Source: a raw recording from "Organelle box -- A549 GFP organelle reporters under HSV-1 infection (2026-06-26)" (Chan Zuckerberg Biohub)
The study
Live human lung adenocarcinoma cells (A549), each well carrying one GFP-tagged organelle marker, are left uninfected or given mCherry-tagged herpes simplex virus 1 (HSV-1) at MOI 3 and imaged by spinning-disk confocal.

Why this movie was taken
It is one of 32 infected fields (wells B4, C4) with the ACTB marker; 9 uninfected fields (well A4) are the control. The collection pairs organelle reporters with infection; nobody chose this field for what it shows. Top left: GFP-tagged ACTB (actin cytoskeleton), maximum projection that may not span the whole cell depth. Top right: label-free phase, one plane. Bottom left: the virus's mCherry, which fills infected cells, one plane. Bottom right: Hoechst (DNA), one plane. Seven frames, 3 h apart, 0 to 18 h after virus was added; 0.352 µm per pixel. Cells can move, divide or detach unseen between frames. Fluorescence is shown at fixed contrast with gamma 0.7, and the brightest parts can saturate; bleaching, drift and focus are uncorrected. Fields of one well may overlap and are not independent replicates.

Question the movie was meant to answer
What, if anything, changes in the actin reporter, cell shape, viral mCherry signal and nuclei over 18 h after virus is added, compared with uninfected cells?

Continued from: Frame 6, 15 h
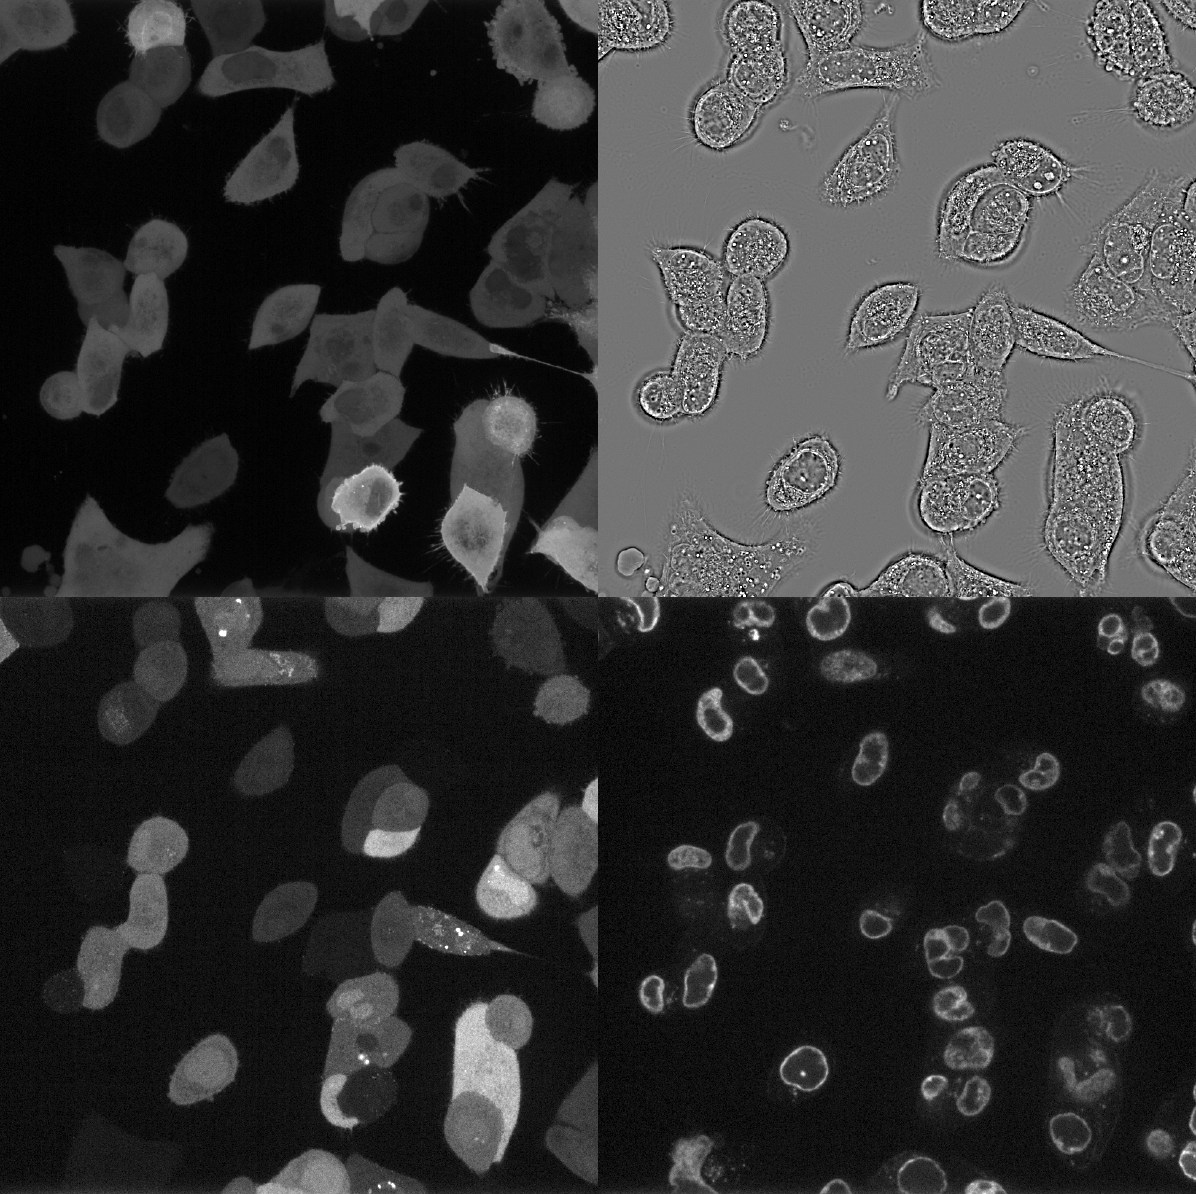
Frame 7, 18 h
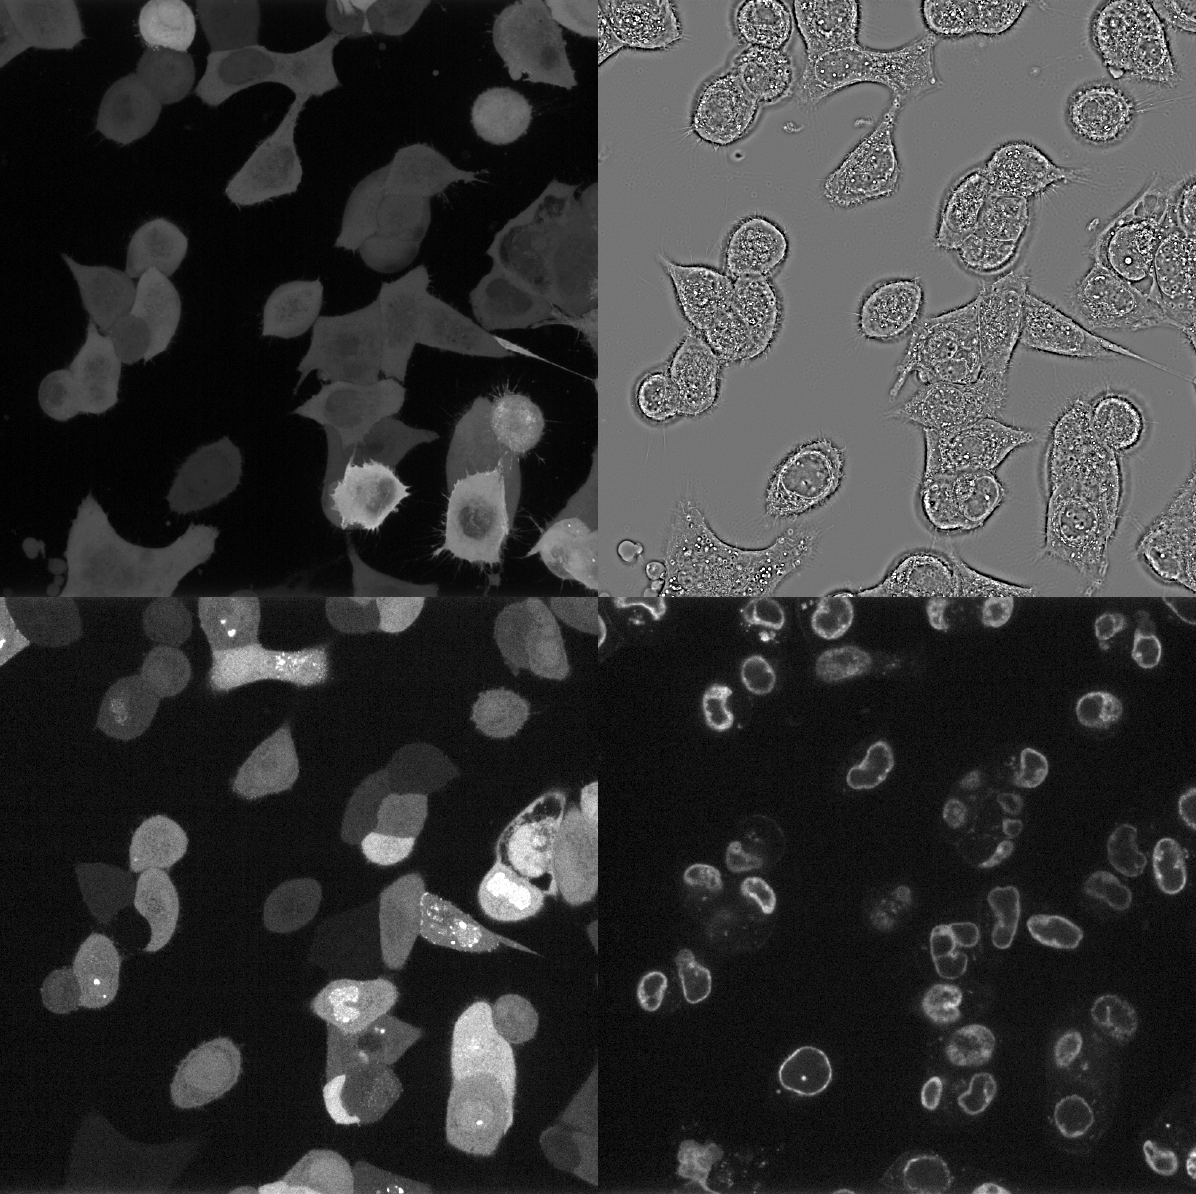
Late infection is now marked less by new mCherry-positive cells than by rising viral reporter and its redistribution. mCherry climbs in the teardrop cell and the spread upper cell, whose reticular patch has broken into scattered puncta, perhaps endolysosomes or aggregates. The patches over nuclei in the central column and right-hand cluster have brightened strongly since 15 h, suggesting continuing nuclear accumulation. One cluster cell has a thin mCherry shell around dark spaces and a compact bright body; the body contains the cell's Hoechst-rimmed nucleus, and ACTB-GFP is also low in the spaces, so it has more probably vacuolated than enclosed another cell.

Most Hoechst rims persist. The touching pair's weaker ACTB expresser again shows a compact nuclear rim, so my suggestion that its boundary was failing is weakened.

Infected cells still move and remodel actin: the upper-right round cell separates from its neighbour, central cells broaden against each other, and the diamond shortens into a spiky block. There is no widespread lysis by 18 h. ACTB-GFP stays diffuse but is about a quarter dimmer over the cells than at 3 h, against less than a tenth in uninfected fields, so bleaching alone is unlikely to explain it; reduced reporter synthesis in infected cells is one possibility. Uninfected cells have by now spread and multiplied, with filled nuclei, so retraction and chromatin rims go with infection.

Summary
HSV-1 needs the host nucleus to express its genes and copy its genome, while actin governs the cell's adhesion and shape. At 0 h the A549 cells are mostly spread, with diffuse ACTB-GFP and no mCherry. One cell is barely positive at 3 h, a few are clear by 6 h, about a dozen more are detectable at 9 h, most by 12 h and nearly all by 15 h. The stagger probably reflects differences in virus dose and entry time.

Hoechst becomes confined to rims around dark interiors, first in early-positive cells and widely by 12 h. In other HSV-1 work, growing replication compartments displace chromatin this way (PMC6832731).

Cells retract and round from 3 h, most obviously by 6 h and often before detectable mCherry. From 9 h some re-elongate or broaden, and a few round again, so actin and adhesion still remodel. By 18 h mCherry is brighter and concentrated in nuclear patches and puncta, without widespread lysis.

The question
The movie, set beside three uninfected fields of well A4, largely answers this. Viral mCherry clearly rises (none at 0 h, few cells at 6 h, nearly all at 15 h, brighter at 18 h); uninfected cells never show it. Nuclei go from filled Hoechst to rims: about half are rim-bright from 12 h, none at any time in the uninfected fields. Cells go from spread to rounded or spindle-shaped, and the area covered by ACTB-GFP falls from 66% of the field at 3 h to about 40% from 6 h on, with changes of shape but little net recovery. Two other infected fields do the same, whereas uninfected cells keep dividing and spread to cover about 80 to 90% of the field. Retraction and chromatin rims therefore go with infection, although all controls come from one well. ACTB-GFP stays diffuse, but over the cells it dims by about a quarter from 3 to 18 h, against less than a tenth in uninfected fields. Bleaching alone is thus unlikely; thickness, focus or reduced reporter synthesis could contribute. Stress fibres were hardly resolved at the outset, so filament loss cannot be judged.

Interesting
1. Contraction precedes detectable mCherry and is partly reversible in single cells. Its absence from uninfected fields argues against general culture stress, but not against an effect of the inoculum or of virus entry. In neuronal cells HSV-1 remodels F-actin in two phases through its US3 kinase (PMC13431605); whether this operates here is a guess. UV-inactivated virus controls, imaged every few minutes with and without ROCK inhibition, would separate entry from gene expression.

2. Some cells appear nested: from 6 h a round cell and a small, strongly mCherry-positive cell sit in the hollow of a larger, weaker one, and by 15 h both lie largely within its outline. This could be engulfment or simple overlap; my confidence in engulfment is low. The right-hand cluster cell with a thin mCherry shell at 18 h is more probably vacuolated, because its bright body contains the nucleus. Membrane-labelled z-stacks would tell.

3. The solitary cell's nuclear profile enlarges from about 185 µm² at 6 h to 300 µm² at 18 h as its chromatin thins to a rim with one bright focus. Infected Vero nuclei also swell, from about 690 to 1,030 µm³ by 12 h (PMC6832731), so compartment growth could expand it, though flattening or focus might contribute; my confidence is moderate. Measure nuclear volume in 3D with ICP8 staining, with and without a viral polymerase inhibitor.

